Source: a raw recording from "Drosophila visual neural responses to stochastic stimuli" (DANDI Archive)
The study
The authors change ion channel expression in single cell types of the fly's motion-detection circuit and ask how the timing of excitatory and inhibitory inputs sets the speed tuning of motion detection. Direction-selective T4 cells (light edges) receive excitation from Mi1 and Tm3 and inhibition from Mi4 and the amacrine cell CT1.

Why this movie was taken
It is one of many recordings of visual responses of single cell types. This is a female control fly with no manipulation listed (Mi4_GC6f); the collection also has Mi4 flies with RNAi against the calcium channel cacophony. One grayscale panel shows Mi4 neurons in the optic lobe of a living fly expressing GCaMP6f (brighter when calcium rises; 930 nm excitation). The clip is an excerpt of 780 raw frames from 11577, averaged in fours: 195 frames, about 0.31 s apart, 0 to 59.69 s, assuming 13 Hz (the series header says 3 Hz, taken to be an error). Averaging hides faster changes. Visual stimuli were used in the session, but what was shown during this clip is not stored. Frames appear already motion-corrected, so jumps or black margins may occur; stripes or uniform flicker are probably stray stimulus light. Contrast is fixed within the clip; scale and orientation are unknown. The clip was not chosen for its content and may be uneventful.

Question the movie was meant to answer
Does the calcium signal of Mi4 neurons change over time during the visual-stimulus session, and if so where, how quickly and how uniformly across the field?

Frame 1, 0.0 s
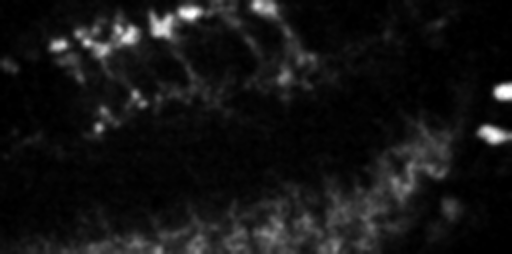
Mi4 neurons are medulla columnar cells, known from other work to repeat once per visual column and to release GABA onto the base of T4 dendrites in the inner medulla (PMC5435463). Mi4 depolarises when its part of the scene brightens (PMC8891015), and its signal is slow and sustained, so together with CT1 it supplies T4's delayed inhibition, while Mi1 and Tm3 bring faster excitation. That timing difference helps set the direction and speed T4 prefers. Calcium entering through voltage-gated channels, including cacophony at release sites, should raise GCaMP6f fluorescence. This control fly shows the normal case: whether Mi4 calcium changes over the minute, where and how uniformly.

At the start, the labelled neurons show a columnar, layered layout: bright varicosities are joined by thin neurites to a second tier of smaller swellings, probably parts of the same columns at different depths. I call the tier farther from the dark gap outer and the nearer one inner, only by position; which faces the eye is not known. Across the gap lies a dimmer, continuous mesh of fine processes, which could be another Mi4 arbor layer or off-target cells; no neurites visibly bridge the gap. The two brightest bodies, at the edge, are possibly somata or thick neurites. One frame cannot separate high calcium from strong expression or dense membrane, so this is only a baseline.

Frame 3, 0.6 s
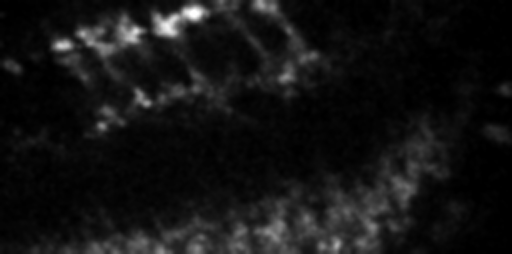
The brain has probably shifted slightly in depth, so this interval is weak evidence for a calcium change in Mi4. The two bright bodies at the edge lose most of their signal within 0.6 s, passing through an intermediate level. GCaMP6f can fall within a few hundred milliseconds when neurons extrude calcium after activity, but somata usually clear it more slowly than fine neurites do, and this fall is not confined to those bodies. A small round profile near the mesh nearly vanishes too, and the adjoining end of the mesh changes its fine pattern. Meanwhile, the thin neurites joining the two columnar tiers become easier to trace, as expected if the plane now cuts more of their length.

The columnar varicosities stay bright and show no clear shared rise or fall. Muscle contractions or breathing-related movements could displace the brain this way, though a real calcium drop in the edge bodies is not excluded; their return together with the same neighbours would favour movement.

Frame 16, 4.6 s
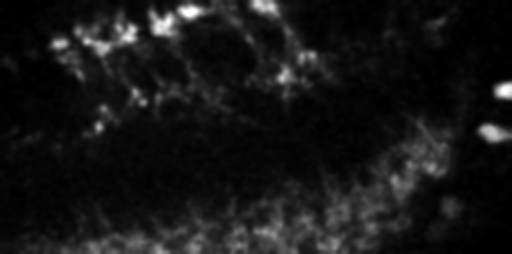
The focal plane probably passes through different depths of the optic lobe here, so most of this change need not be Mi4 activity. The two edge bodies rebound to nearly half their starting brightness at 0.9 s, then fall almost to background by 1.2 s, losing over 80% in 0.3 s, faster than GCaMP6f usually decays in somata. They recover unevenly from 1.8 s, the upper one bright by 3.4 s and the lower one only by 4.6 s, when it sharpens into a tapered shape, as a soma joining its neurite would look. As they brighten, a fine straight process emerges at the mesh end and another faint process beyond the columns, while a small spot on the far side fades.

The earlier test is only partly met: the round profile near the mesh is strong at 1.2 and 2.2 s, when the edge bodies are dim, fades by 3.4 s, and partly returns with them by 4.6 s. A tilting brain could produce this mismatch, and so could separate calcium changes in those bodies.

The outer varicosities mostly stay bright. At 1.5 s the cluster at the end nearest the edge bodies dims as the one at the opposite end brightens, so there is no evidence of a shared Mi4 calcium response across columns.

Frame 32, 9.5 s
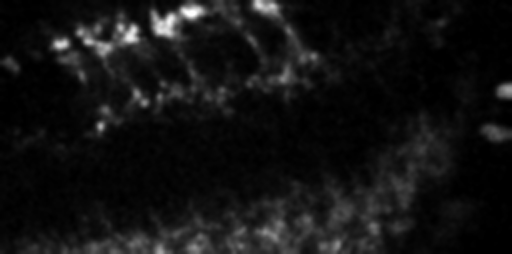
The optic lobe most likely slides back toward its earlier depth, so this is again weak evidence for Mi4 calcium. The view is nearly steady until about 7 s. Then the two edge bodies, the adjoining mesh end, its fine straight process and the round profile beside it all dim, with a partial recovery near 8.3 s before the edge bodies lose over 40% of their brightness between 9.2 and 9.5 s. As they fade, the small spot on the far side, lost when the edge bodies brightened earlier, returns from about 8 s. Opposite changes at the two ends fit a tilting or drifting brain better than a shared calcium fall, and the round profile fades with the edge bodies, as it did in the first 0.6 s.

The columns agree: connecting neurites become easier to trace, and in the inner tier one cluster weakens while small swellings appear nearby. The outer varicosities barely change, so Mi4 terminals there show no clear common response, though a steady calcium level or small signals cannot be excluded.

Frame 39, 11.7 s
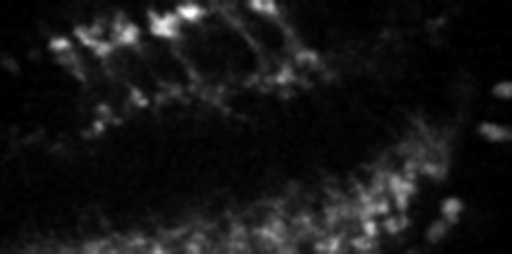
The optic lobe probably keeps moving through the focal plane, now faster and along more than one axis, so little of this change can be credited to Mi4 calcium. The edge bodies flare at 9.8 s together with the mesh end, its fine straight process and the round profile. All of them fade by 10.5 s, when the edge bodies almost vanish. GCaMP6f could follow such a transient, but the fine process comes and goes with it, as expected if different tissue enters the plane.

By 10.8 s the round profile and a smaller neighbour return with the nearby mesh while the edge bodies stay faint, the same mismatch seen at 1.2 s. That recurrence favours repeated tilting over independent calcium responses. By 11.7 s all brighten, and the far-side spot fades again.

Inner-tier swellings sharpen at 10.5 s, and a thin oblique process then appears beside them. Most outer varicosities hold steady, but from 10.2 to 10.5 s the cluster nearest the edge bodies dims by about a quarter to a third while the one at the opposite end brightens. Both revert by 10.8 s. Opposite, brief changes at the two ends of the row fit tilt and give no clear shared Mi4 response.

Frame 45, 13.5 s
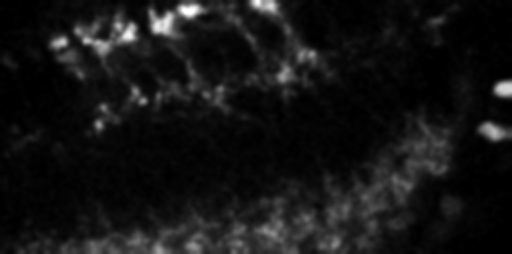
The optic lobe probably returns to the depth it occupied near 4.6 s, so this change still says little about Mi4 calcium. Until 12.3 s the round profile, its smaller neighbour and the coarse swellings at the mesh end stay bright, though the two profiles dip at 12.0 s. By 12.6 s they have dimmed sharply, and by 12.9 s the two profiles have almost gone. The edge bodies then brighten to 13.5 s, while the fine straight process sharpens within a dimmer, finer mesh and the faint process beyond the columns becomes clearer. The same combination of structures recurring is what revisiting a depth would produce; calcium alone would have to switch all of them together in opposite directions.

The edge bodies briefly part at 12.6 s, when the lower one dims as the upper one brightens, so they probably lie at different depths, though separate activity remains possible. At 12.0 s the outer cluster nearest the edge bodies again dims while the opposite end brightens, and both recover; the other outer varicosities barely change, so there is no clear shared Mi4 response.

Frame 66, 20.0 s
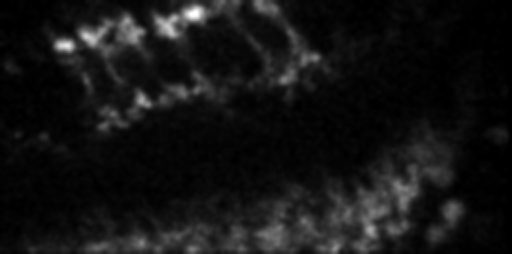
The optic lobe first holds nearly still, then probably slips to another depth, so the steady phase says more about Mi4 than the late change. From 13.5 to 16.6 s the same columns, mesh and edge bodies stay in view with only small brightness differences. Mi4 therefore shows no large shared calcium response here, although sustained calcium or weak local signals could be missed.

At 17.8 s the edge bodies, mesh end and round profile flare together without the columns, the lower body rising by half, much as at 9.8 s. This could be activity or a small depth shift. Between 18.2 and 18.5 s the edge bodies then lose about 70% of their brightness and the fine straight process fades. The round profile flickers back at 19.4 s and again, with its smaller neighbour, at 20.0 s, when the edge bodies are nearly gone.

By 20.0 s some outer varicosities change too: two clusters dim, and the row separates into more distinct groups, with neurites leading to a more continuous inner tier. This repeated arrangement fits neighbouring Mi4 columns cut at a new depth; calcium alone would not readily redraw their outlines.

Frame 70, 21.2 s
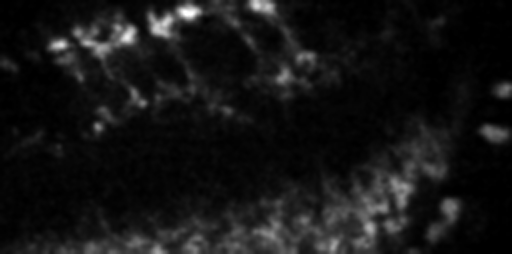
The optic lobe probably keeps shifting through the focal plane, so the changes in its Mi4 arbors still cannot be read as calcium. Between 20.0 and 20.3 s the edge bodies reappear while the round profile and its smaller neighbour almost vanish. By 20.9 s that pair has returned as the upper edge body dims, and by 21.2 s all are bright, as at 11.7 s. Separate calcium transients could do this, but the repeated trade-off fits tilting tissue better.

The columns change form as well. Inner-tier swellings resolve into small, discrete bouton-like spots, and by 20.6 s an oblique process emerges beneath them, becoming beaded by 21.2 s as the middle of that tier thins. Two neighbouring outer clusters, distinct at 20.0 s, now look joined by a bright bridge, probably overlapping branches of adjacent columns. The inner-tier dimming might include a calcium fall in Mi4 terminals, but the outer varicosities stay bright overall and show no shared response.

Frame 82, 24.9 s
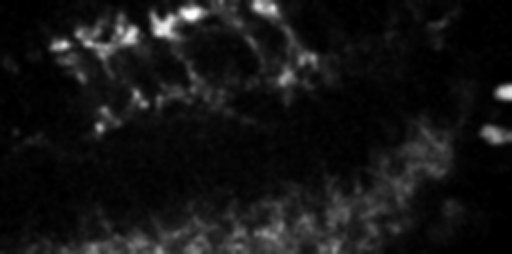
The optic lobe probably drifts back to the depth seen near 4.6 and 13.5 s, so these changes still say little about Mi4 calcium. By 22.2 s the edge bodies, round profile and mesh end have all dimmed together, and at 22.8 s all of them recover together. A shared calcium fall and rise could do this, but they then separate: by 23.4 s the round profile fades, and by 23.7 s it has almost gone while the upper edge body climbs. By 24.3 s both edge bodies are bright beside the fine straight process, a combination that largely holds to 24.9 s.

The lower edge body shows a curved, brighter margin from 23.7 s, possibly cytoplasm around a nucleus, since GCaMP6f is usually weak in nuclei; this modestly supports a soma.

Inner-tier swellings sharpen by 23.7 s as the oblique beaded process fades. The outer cluster nearest the edge bodies brightens at 22.8 s with the general recovery, but the others hold steadier, again showing no clear shared Mi4 response.

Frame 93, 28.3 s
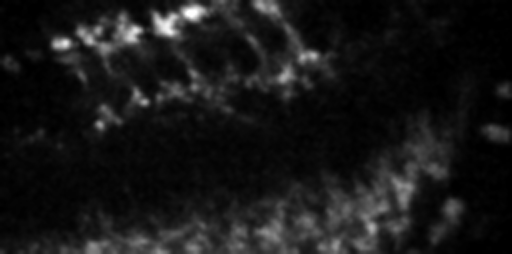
The Mi4 neurons show about two quiet seconds, then the optic lobe probably slips to another depth again. From 24.9 to 26.5 s the columns, mesh and edge bodies differ little, so Mi4 has no large shared calcium response here, though a sustained level or small signals could be missed.

By 27.1 s the fine straight process and round profile weaken while the edge bodies stay bright. At 27.7 s the edge bodies drop sharply, at 28.0 s they rebound, the upper one almost fully, and by 28.3 s they are faint again as the round profile, its smaller neighbour and the coarse mesh swellings return. A fall, rebound and fall within 0.6 s is fast for GCaMP6f in a soma, and the lower edge body now looks blunt rather than tapered, as a different cut through a soma would. A calcium fall could dim it but would not readily reshape it.

The inner tier becomes more continuous between columns. In step with the edge bodies, the outer cluster nearest them dims, recovers and dims while the opposite end does the reverse; the rest hold steady, so there is no clear shared response.

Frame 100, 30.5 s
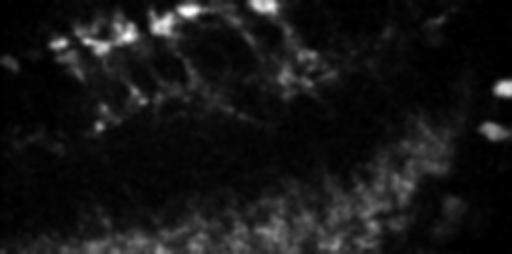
The optic lobe probably rocks back and forth through the focal plane rather than settling, so the edge bodies' flare is weak evidence for calcium entry. They brighten at 29.2 and 29.8 s, dim at 29.5 and 30.2 s, then jump to their brightest of this interval by 30.5 s, the lower one tapered again. The round profile is strong at 30.2 s and faint at 30.5 s. GCaMP6f can rise this fast, but fine processes in the mesh also blur at 29.5 and 30.2 s and sharpen at 29.8 and 30.5 s, as expected if tissue moved during averaging.

A faint process beyond the columns returns with the bright edge bodies, as before, but the straight process beside the mesh stays weak, so this is probably not exactly the earlier depth.

In the Mi4 columns, two compact inner-tier swellings open into a looser, ring-like cluster and the links between columns thin. At 30.2 s the columns smear, and most outer clusters dim slightly before recovering by 30.5 s. A shared calcium dip could lower them together but would not blur them, so movement is likelier and there is no clear shared response.

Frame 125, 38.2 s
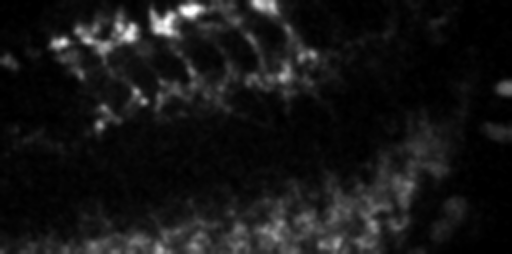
The optic lobe probably holds one depth for about five seconds, then slips, while a stretch of the Mi4 inner tier changes on its own slower schedule. From 30.8 to 36.0 s both edge bodies stay bright and keep their shape beside the fine straight process. If they are labelled somata, this shows no large transient in them, although a sustained calcium level would look the same.

The inner tier begins to change while the edge bodies are still bright: its stretch nearest the edge bodies more than doubles in brightness between 34.8 and 36.6 s, while the outer clusters change by about a tenth or less. This could be a calcium rise confined to Mi4 terminals, the strongest hint of one so far. But a new neurite comes into view above that stretch at the same time and the swellings join into a more continuous band, so a slow drift of the columns through the plane is at least as likely.

At 36.3 s the edge bodies, mesh end and round profile flare together, as at 17.8 s. The edge bodies then lose over half their brightness between 36.9 and 37.2 s and stay dim to 38.2 s; the straight process disappears and the mesh softens. The round profile and coarse swellings stay faint, as at 18.5 s, so this slip stops short of the depth seen at 28.3 s.

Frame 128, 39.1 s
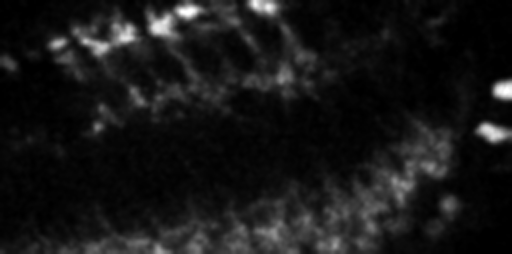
The optic lobe most likely jumps in depth within a single 0.3 s step, so the sudden brightening of the edge bodies is weak evidence for calcium entry. They stay dim until 38.8 s, while the round profile and its smaller neighbour fade and the mesh end softens slightly. By 39.1 s both edge bodies are very bright, the upper one nearly tripling and the lower one rising about fivefold and regaining its bent, sharp outline. The mesh end resolves into coarse swellings with a thin oblique process, and the round profile returns as a compact spot.

GCaMP6f could rise this fast if the edge bodies fired together, but calcium would not readily sharpen their outlines and the mesh at once. The same set was bright together at 0.0, 9.8 and 17.8 s, and the mesh now looks most like 9.8 s, so the plane has probably returned near that depth.

In the Mi4 columns, the inner swellings and connecting neurites blur over the same step, with little net change in inner-tier brightness. That is what a shifted cut or movement during averaging would do, and it gives no sign of a calcium fall. The outer varicosities stay bright, without a clear shared response.

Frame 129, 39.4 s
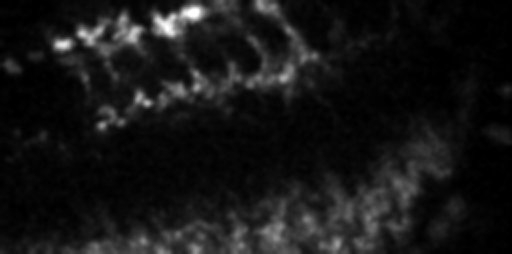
The optic lobe most likely swings straight back out of the depth it reached at 39.1 s, so that step was a brief excursion rather than a lasting return. Both edge bodies lose about 90% of their brightness within 0.3 s. GCaMP6f takes a few hundred milliseconds to lose even half to most of its signal after a calcium rise, and large somata usually clear calcium more slowly still, so a near-total loss this fast is hard to explain by calcium alone. The round profile fades too, and the coarse swellings at the mesh end soften into a dim haze, as out-of-focus tissue would.

The Mi4 columns do the opposite: connecting neurites sharpen and the inner swellings brighten into a nearly continuous band, much as at 36.9 s. Rising calcium in these terminals could contribute, but the clearer outlines favour refocusing. The outer row splits: the cluster nearest the edge bodies dims by about 40% while the one at the opposite end brightens by over a third, and those between change little. Mi4 therefore shows no shared response; opposite changes at the two ends fit a tilt.

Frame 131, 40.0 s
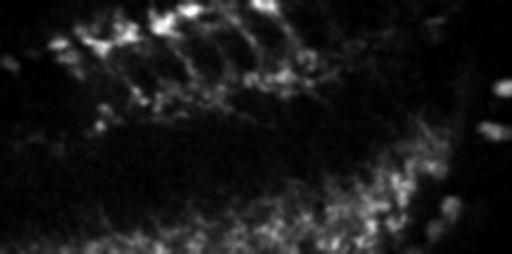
The optic lobe probably swings back toward the depth seen at 21.2 s, this time in stages, so the renewed brightening is again weak evidence for calcium entry. Both edge bodies recover by 39.7 s, while the round profile and its smaller neighbour stay dim until 40.0 s. The mesh end changes progressively: its haze resolves into coarse swellings and a thin oblique process. Separate calcium rises could produce that stagger, but tissue tilting through the plane would also bring these structures into focus one after another, and it better explains the sharpening.

In the Mi4 columns, the nearly continuous inner band breaks into dimmer, scattered bouton-like spots, with a faint oblique process beneath them and a small ring-like swelling at one end. Different stretches of the connecting neurites come into view and stay sharp, unlike at 39.1 s, so the cut is not identical. A calcium fall could dim the inner terminals but not rearrange them. The outer varicosities stay bright, with no clear shared response.

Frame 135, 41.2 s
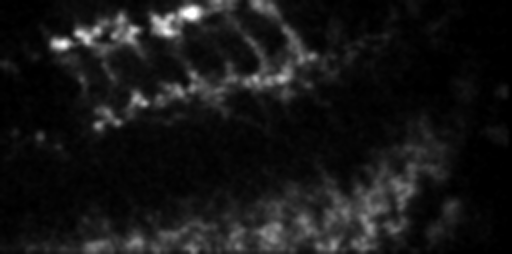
The optic lobe probably rocks between two depths and then slips back toward its position at 39.4 s, so the final dimming is again weak evidence for a calcium fall. At 40.3 s the round profile nearly vanishes and the fine straight process sharpens, while the upper edge body loses about half its brightness. By 40.6 s the profile is back and the process is gone. The edge bodies and mesh end then weaken together, and the edge bodies drop to near-invisible in the last 0.3 s, fast for GCaMP6f decay in somata. A motion-correction margin trims the upper body at 41.2 s, so part of its loss is sideways movement, but the lower body lies mostly clear of the margin and fades too.

The Mi4 columns show the same reversal. The ring-like swelling at one end gives way to a compact spot at 40.3 s, returns at 40.6 and 40.9 s, and is replaced again at 41.2 s, as the inner tier tightens into a nearly continuous band. Calcium would not swap shapes this way. Outer varicosities become more discrete, and at 41.2 s the cluster nearest the edge bodies dims by over 40% as the opposite end brightens, probably a tilt carrying one end out of the plane; there is no clear shared response.

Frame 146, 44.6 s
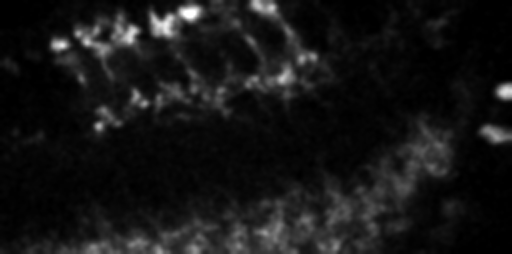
The optic lobe probably drifts back over about three seconds toward the depth seen near 4.6 and 24.3 s, so the edge bodies' rise is again weak evidence for calcium entry. From 41.5 s the round profile and its smaller neighbour strengthen while the edge bodies stay almost invisible; by 42.2 s the edge bodies return as that pair fades, the trade-off seen before. The pair then reappears for one step, at 42.8 s, together with the edge bodies. The edge bodies climb unevenly, dipping at 44.0 s, and are brightest at 44.6 s, when the lower one's bent outline sharpens. The coarse mesh swellings soften from 43.1 s, and the mesh end resolves at 44.6 s into a fine straight process and a curved rim. Calcium could lift the edge bodies but would not redraw that mesh.

In the Mi4 columns, the inner stretch nearest the edge bodies reaches its brightest so far at 43.1 to 43.4 s, then loosens into separate swellings, one compact and bright. It has stayed bright through several rocks of the plane since 36 s, so a slow calcium rise in these terminals is possible, though a new cut through them is not excluded. The outer cluster that dimmed at 41.2 s largely recovers by 43.1 s, supporting its having left the plane. The outer varicosities show no clear shared response.

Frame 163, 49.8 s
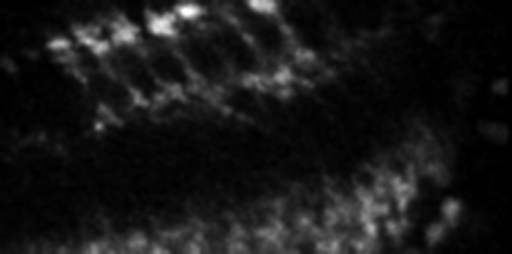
The optic lobe probably holds one depth for almost three seconds, then slips in two stages, so the late dimming is again weak evidence for a calcium fall. From 44.6 to 47.1 s the edge bodies keep their shape beside the mesh end's curved rim. The Mi4 columns change little, showing no large shared calcium response. At 47.4 s the edge bodies, mesh end and round profile flare together for one step, the lower body rising by two thirds, as they did at 36.3 s just before the last slip.

Between 47.7 and 48.0 s the edge bodies lose about two thirds of their brightness and the mesh end dims sharply while the columns hardly change. A local calcium fall could do this, but the mesh also loses its fine structure, favouring tilt. At 49.2 s, and more strongly at 49.8 s, the round profile, its smaller neighbour and the coarse mesh swellings return while the edge bodies stay faint, as at 28.3 s.

Connecting neurites and the oblique process then become traceable, while the outer varicosities stay bright but blur together. A motion-correction margin again trims the upper edge body at 49.5 and 49.8 s, supporting tissue movement.

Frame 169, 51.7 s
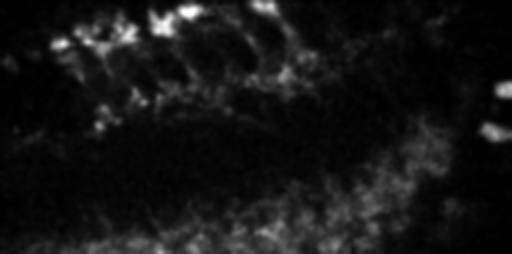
The optic lobe probably rocks in stages back toward the depth seen near 44.6 s, so the edge bodies' rise is again weak evidence for calcium entry. They are almost invisible at 50.2 s, partly return at 50.5 s, drop at 50.8 s, then climb to bright by 51.7 s, the lower one regaining its tapered, bent form. The round profile weakens at 50.5 s, is strong again by 51.1 s, and has nearly gone by 51.4 s as the coarse mesh swellings soften and the fine straight process reappears.

At 50.8 s the Mi4 columns and mesh smear and dim together, then sharpen within 0.3 s. A shared calcium dip could lower brightness but would not blur neurites, so movement during averaging is likelier; it probably also explains the merged varicosities at 49.8 s.

The inner tier ends dimmer and more broken, its oblique process fading. Calcium could fall in these terminals, but the outer varicosities become bright and discrete again with no clear shared response.

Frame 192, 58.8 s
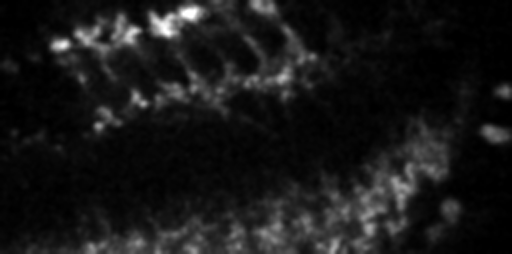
The optic lobe probably holds one depth for about four seconds, then starts another slip, so the final dimming is again weak evidence for a calcium fall. By 52.9 s the edge bodies, mesh end and round profile brighten together, then hold their shapes beside the fine straight process to 57.2 s, the lower body fading by about a quarter. A local calcium rise could do this, but the Mi4 columns do not share it, and a slight tilt would also fit.

By 57.5 s the edge bodies have dimmed by half with the columns little changed. At 58.2 s the round profile and coarse mesh swellings return, and by 58.8 s the lower edge body is blunter and the inner tier more continuous, as at 28.3 s. The inner stretch that had been bright since about 36 s has meanwhile fallen by half at 53 s and risen again by 58.8 s, so it too follows the tissue's position at least partly.

The edge bodies' falls began near 10, 18, 27.5, 37, 48 and 57.5 s, 8 to 11 s apart. Retinal muscles could contribute: Drosophila holds its retina steady, then moves it rapidly, both spontaneously and in response to visual motion (PMC10103069). A repeating stimulus could set the pace. The outer varicosities show no clear shared response.

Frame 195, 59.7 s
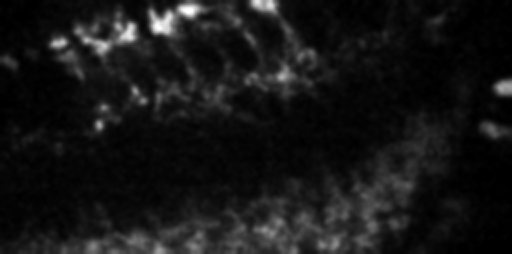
The optic lobe probably moves on through another depth, so the final frames again say little about Mi4 calcium. Until 59.1 s the round profile and its neighbour brighten slightly, then halve by 59.4 s and nearly vanish by 59.7 s as the coarse mesh swellings fade into haze. The upper edge body brightens from 59.4 to 59.7 s while the lower one dims, then partly recovers in a narrower, tailed shape. This parting resembles 12.6 s and fits two bodies at different depths, though separate activity remains possible.

In the Mi4 columns, the inner band thins and breaks up, and a ring-like swelling forms at its end, as at 40.0 s, beside a blurred mesh that closely resembles 12.9 s. The plane is therefore probably passing through a depth it has crossed before, on its way between the two states seen all along. Calcium could dim those terminals but not redraw them.

The outer varicosities stay bright, some becoming more distinct. Over this minute, Mi4 shows no clear shared calcium response; sustained, small or local signals could be hidden by tissue movement.

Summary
Mi4 neurons repeat once per visual column in the medulla. Other work shows that they depolarise to brightening (PMC8891015) and release GABA onto the base of T4 dendrites (PMC5435463), helping to provide the delayed inhibition that shapes direction and speed tuning. Here, bright outer varicosities connect through thin neurites to an inner tier of swellings; outer and inner are positions only, since orientation is unknown. A dimmer mesh of uncertain identity lies across a dark gap.

The outer varicosities stay bright throughout, but the clusters at the two ends of the row trade brightness, one dimming by up to about 45% as the other brightens. The two edge bodies repeatedly dim and recover: they are bright at 0 s, 13.5 s and 30.5 s, and almost invisible at 41.2 s. As they change, the inner tier switches between separate swellings and a nearly continuous band, while the mesh gains or loses fine processes. Quieter periods include 13.5–16.6 s, 30.8–36.0 s, 44.6–47.1 s and 53–57 s. The optic lobe therefore probably rocked through the focal plane, holding some depths for seconds and leaving others within 0.3 s. Calcium changes could contribute but would not readily redraw these structures.

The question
This movie answers the question only partly. Fluorescence changes clearly and unevenly, but I cannot attribute those changes to Mi4 calcium. The fastest and largest occur in the edge bodies, which lose about 90% of their signal between 39.1 and 39.4 s, together with changes in tissue outline that favour movement. A slower change lies in one stretch of the inner tier, which more than doubles between 34.8 and 36.6 s, brightens further by 43 s, falls by half at 53 s and rises again by 58.8 s. It is the best candidate for calcium in Mi4 terminals, but new neurites appear with it, so a slow drift is at least as likely. The outer varicosities show no clear shared response, and the quiet period at 13.5–16.6 s shows no large one. A sustained calcium level, small local signals or changes faster than the averaging could be missed, and the brightest outer cluster is partly saturated, which could hide a rise. Without stimulus times, the absence of a clear response does not show that Mi4 failed to respond.

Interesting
1. The edge bodies' falls begin near 10, 18, 27.5, 37, 48 and 57.5 s, 8 to 11 s apart, and most follow a brief joint flare of the edge bodies and mesh. Retinal muscles, which hold and then quickly move the retina spontaneously and during visual motion (PMC10103069), other head muscles, or movement set off by a repeating stimulus could drive this. Another Mi4 fly in this collection, with cacophony RNAi, brightens and dims about every 10 s, which makes a shared stimulus cycle worth testing. I am fairly confident of movement, but unsure of its cause. Filming the retina, proboscis and legs alongside a calcium-insensitive marker, with stimulus times, would test it.

2. The mesh forms a continuous layer with no visible neurites linking it to the columns. Mi4 is known to be confined to the medulla, so a mesh in another neuropil would imply off-target expression. I am unsure of its identity. Sparse single-cell labelling with a neuropil stain would show which cells form it.

3. The edge bodies may be somata, as the lower one's brighter margin at 23.7 s suggests, but they lie near the mesh rather than the columns and may not belong to Mi4. My confidence is low. A nuclear marker and a z-stack tracing their neurites would settle it.

